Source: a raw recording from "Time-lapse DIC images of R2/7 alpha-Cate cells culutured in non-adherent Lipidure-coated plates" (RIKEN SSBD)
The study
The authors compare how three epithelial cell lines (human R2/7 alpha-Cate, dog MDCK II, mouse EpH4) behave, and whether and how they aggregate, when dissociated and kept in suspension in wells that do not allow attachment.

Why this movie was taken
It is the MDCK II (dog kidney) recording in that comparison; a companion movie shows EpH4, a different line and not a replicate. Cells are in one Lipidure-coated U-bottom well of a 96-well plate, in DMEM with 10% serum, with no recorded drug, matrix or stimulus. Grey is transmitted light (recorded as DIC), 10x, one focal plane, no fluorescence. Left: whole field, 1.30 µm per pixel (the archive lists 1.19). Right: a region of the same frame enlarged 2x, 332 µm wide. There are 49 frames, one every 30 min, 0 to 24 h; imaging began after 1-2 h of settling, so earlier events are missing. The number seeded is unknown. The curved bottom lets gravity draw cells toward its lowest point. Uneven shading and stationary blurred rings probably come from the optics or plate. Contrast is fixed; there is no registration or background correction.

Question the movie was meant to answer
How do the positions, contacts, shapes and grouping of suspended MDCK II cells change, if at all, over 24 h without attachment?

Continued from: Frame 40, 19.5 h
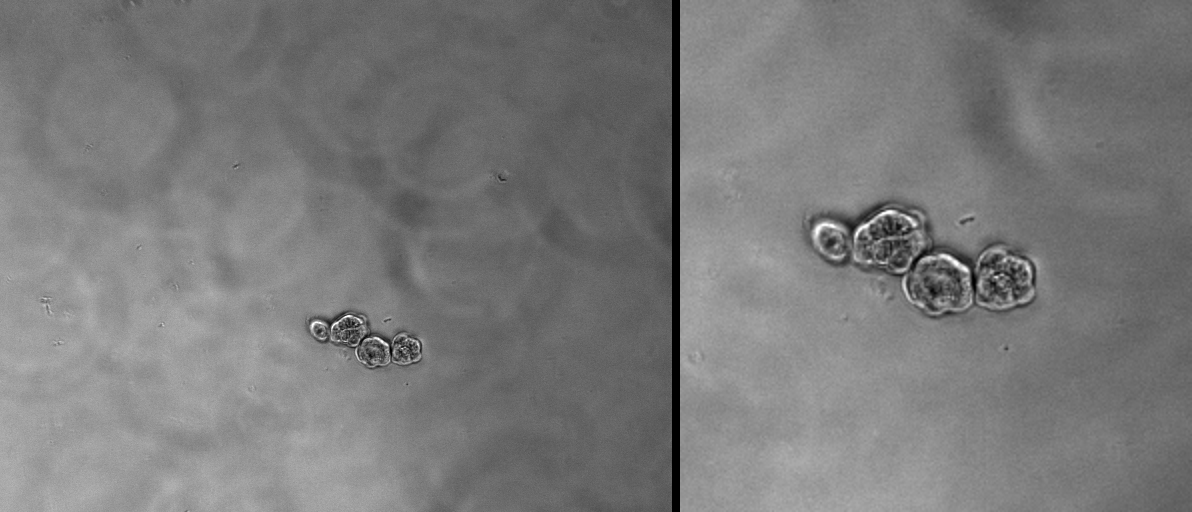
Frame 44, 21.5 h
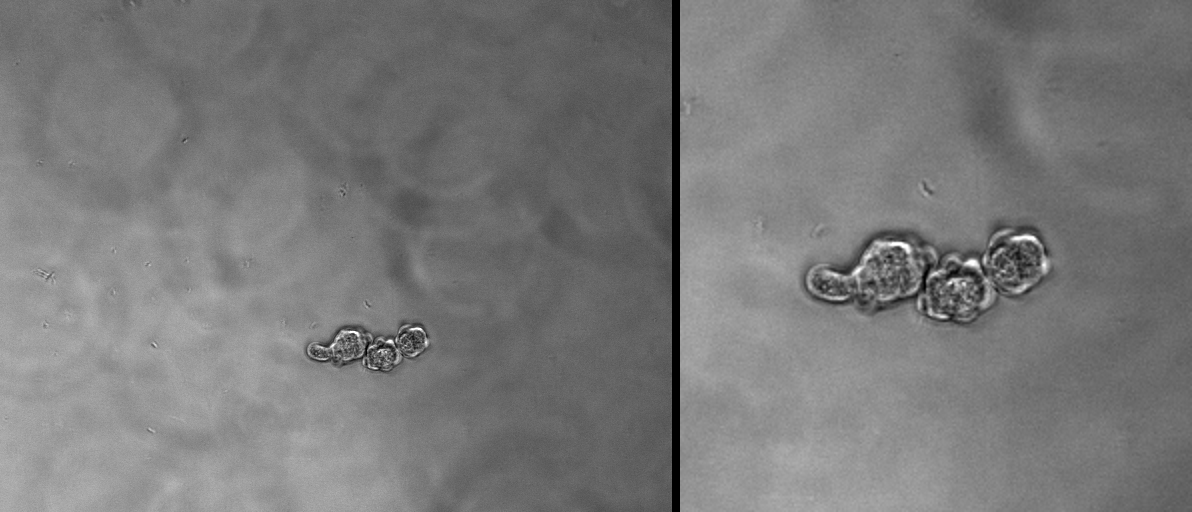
The MDCK II lobes keep remodelling individually while staying linked in a chain, so their contacts hold them together without fusing them. The seams across the upper mass persist at 20.0 h, become outlines of several rounded cells by 20.5 h, then fade into a granular body with a smoother edge. Renewed E-cadherin contact expansion could explain this, but turning or defocus could also hide the borders; the line I noted at 19.5 h did not last as a cleft.

The other lobes trade states: the right-hand one smooths and rounds by 20.5-21.0 h, while the middle one bulges along its free edges by 21.5 h, through loosening cells or blebbing. Their broad border has shrunk toward a corner as the right-hand lobe tilts upward, so the adhesion I thought was spreading there was not secure.

The end cell now engages more: its narrow contact broadens from 20.5 h, and by 21.5 h it forms a bent tail nearly continuous with the upper mass. Contact growth is likely, though overlap could exaggerate it.

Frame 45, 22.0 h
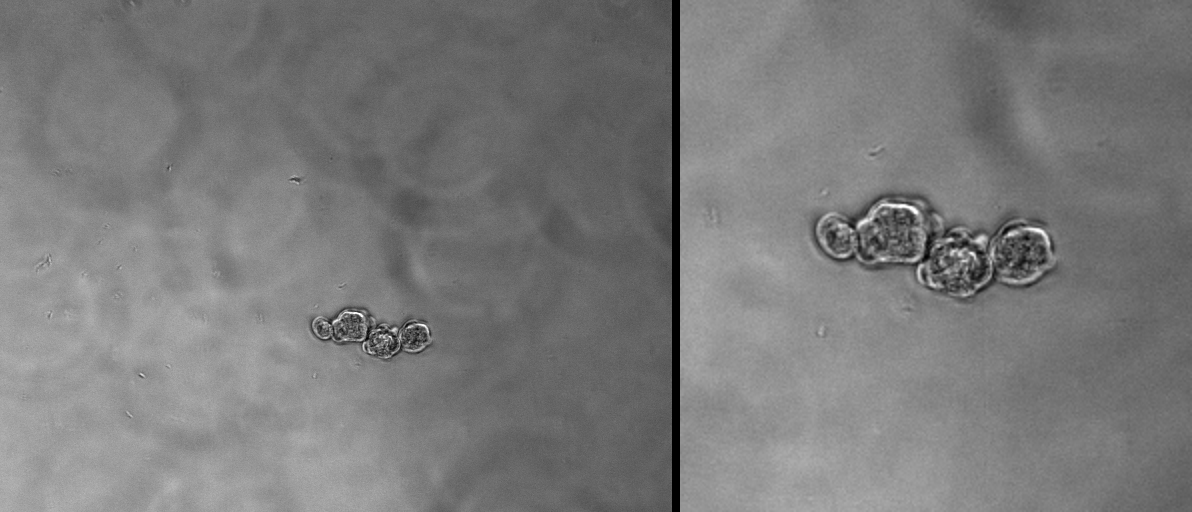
The MDCK II lobes are tightening as separate units while their links rearrange, so cohesion within each lobe still outpaces fusion between them. The upper mass draws its marginal bulges into a crisp, smooth, somewhat blocky outline, and the middle lobe loses most of the bulges along its lower side, though a few remain on top. Renewed E-cadherin contact growth under cortical tension would do this. The quick reversal of the middle lobe's bulging argues against irreversible breakup, although turning could also hide the bulges.

The right-hand lobe stays compact and swings back down, so its corner contact with the middle lobe becomes a longer side-by-side border. That junction evidently still pivots without letting go.

The end cell shortens from a bent tail into a round body, with a clear seam against the upper mass. The near-continuity I described at 21.5 h was therefore overlap or a transient contact. Its repeated lengthening and rounding suggests an active, contractile cortex, probably in a living cell, and it remains attached.

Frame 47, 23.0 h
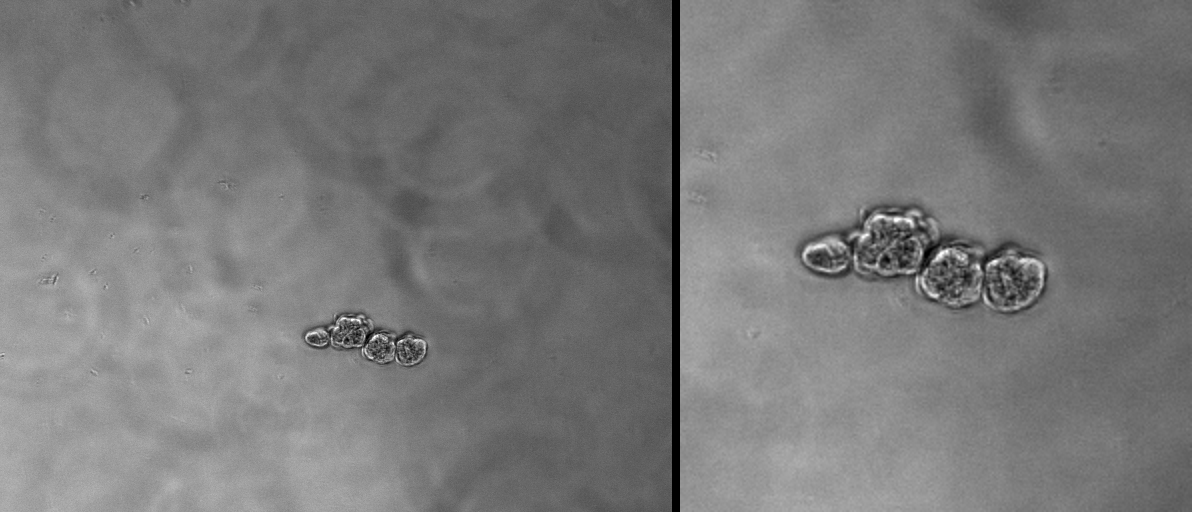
The MDCK II lobes again trade compaction states, so each probably keeps adjusting its own balance of E-cadherin adhesion and cortical tension rather than the chain tightening as a whole. The middle lobe finishes drawing in, losing most of its upper bulges by 22.5 h and becoming nearly round by 23.0 h. The upper mass stays smooth until 22.5 h, then bulges along its top and shows curved seams between cells by 23.0 h, so the tightening I described at 22.0 h did not last there. Contacts may be shrinking as cells round up, although turning could expose hidden borders.

The middle and right-hand lobes now abut along a flatter, longer border, but a clear seam remains: they are pressed together or adherent, not fused. Earlier reversals warn against calling this junction stable.

The end cell goes from round to teardrop, then spindle-shaped, while keeping a small contact with the upper mass. That fits an active cortex, though tilting could contribute.

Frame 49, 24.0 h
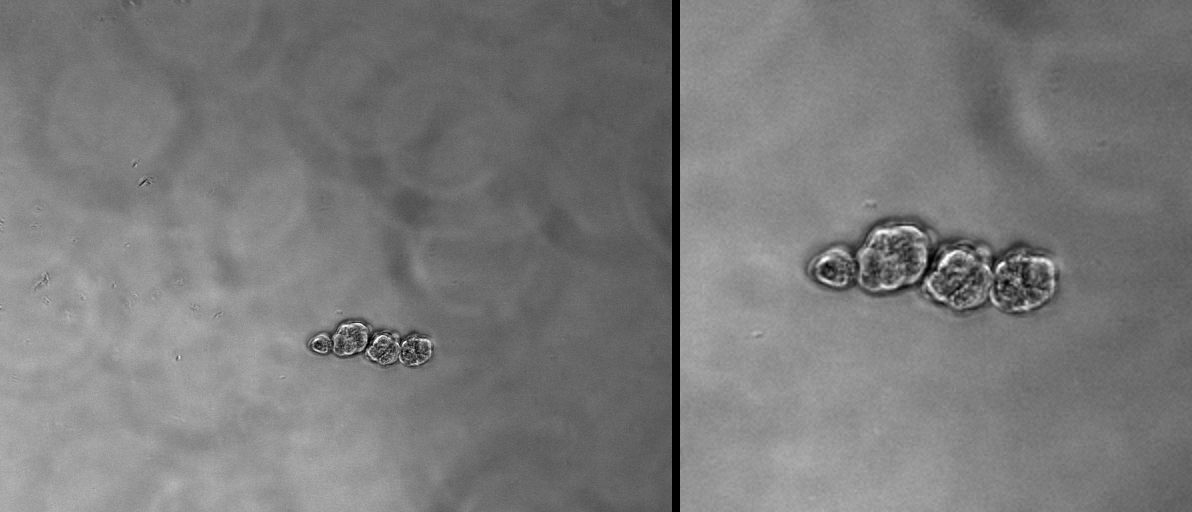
The MDCK II lobes end the recording as a linked chain, still exchanging compaction states. The upper mass draws in most of its top bulges by 23.5 h and is a smooth, tilted oval by 24.0 h, so its loosening at 23.0 h reversed within an hour. Meanwhile, seams and notches appear in the right-hand lobe by 23.5 h, and the middle lobe becomes more angular, with a slanting line inside. Cells there are probably rounding as E-cadherin contacts shrink, although turning or focus could expose existing borders; the line is not evidence of a lumen.

The flatter border between these two lobes shortens by 24.0 h, so it too was not secure. The chain is now straighter than at any earlier time: the angle at its middle lobe has gone from about 140° at 19.5 h to 160-170°, so the lobes are still spreading apart rather than folding together. The end cell shortens from a spindle into a rounded teardrop, still tethered; its dark central spot could be a nucleus, vacuole or focus effect.

Over 24 h, gravity gathered the cells and adhesion built cohesive clumps, but they never fused into one spheroid. Continuing shape changes and little visible shedding argue against widespread anoikis, without proving every cell is viable. Weak inter-lobe adhesion relative to cortical tension is one explanation; lobe surfaces turning apical and non-adhesive is another. Neither is tested here.

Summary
Gravity brings MDCK II cells together in this well, and cell-cell adhesion then works against each cell's contractile cortex, with no substrate to grip. About 20 cells begin round and mostly separate, and nearly all gather by 1-1.5 h. Neighbours flatten against each other from about 1 h and form smooth-edged clumps by 3.5 h, as expected if E-cadherin contacts expand.

Links between clumps are weaker. The two main masses separate at 4-5.5 h, return as a cell chain folds by 7 h, and pack as three lobes at 11.5 h. They open into a C by 14.5 h. The angle at the middle lobe then widens gradually, from about 95° at 16.5 h to 140° at 19.5 h and 160-170° at 24 h, leaving a nearly straight chain with one tethered end cell.

From about 15 h, lobes alternate between smooth and bulged outlines within 0.5-2 h, so compaction looks reversible, although turning and focus contribute. The whole group shifts focal level at about 10-13 h, so changes in paleness and internal detail then are not biological evidence. Cadherin, tension and polarity were not measured.

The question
Partly answered. Scattered round cells gather (0-1.5 h), widen their contacts and form compact clumps (2-3.5 h). The clumps then repeatedly rearrange (4-14.5 h) and unfold into a linked chain of three lobes plus an end cell (16.5-24 h). The cells therefore aggregate, but not into one spheroid within 24 h; the 3.5, 11.5, 19.5 and 24 h frames show this best. In the companion recording, EpH4 cells gather more slowly but draw in their chains and stragglers, form one mass by about 13 h and end compact and nearly round, so this well can support a single aggregate. Overlap in a single focal plane leaves cell number, true contact area and internal structure unresolved. One well per line, with unknown seeding, cannot show how typical the difference is or explain it. The opening 1-2 h are missing.

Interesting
1. Lobes cohere but do not fuse, unlike the EpH4 mass. Their outer surfaces may have become apical and poorly adhesive; MDCK doublets formed by aggregation, and MDCK doublets in low-attachment wells, carry the apical protein gp135 (podocalyxin) on their outer surface [PMC13553070]. The non-fusion is clear, the cause speculative. Test: stain podocalyxin, ZO-1 and E-cadherin over time in both lines, and bring young and old clumps together.

2. Lobes smooth and bulge reversibly, sometimes out of step. The upper mass bulges at 15.0 h and is smooth at 15.5 h with no change in the group's focus. This could reflect fluctuating actomyosin tension, blebbing or cell rearrangement. I am moderately sure the shape changes are real, less so of their cause. Test: 3D imaging at minute intervals with membrane and myosin reporters, then mild myosin inhibition.

3. One cell, apparently the same one throughout, stays tethered for about 20 h, its junction widening to most of its own width at 8-9.5 h and narrowing again, without being absorbed. It might have low cadherin, high cortical tension or poor health. Its persistence is fairly secure, though identity across 30-min gaps is inferred. Test: track labelled cells with E-cadherin and viability reporters, and mix high- and low-cadherin cells.

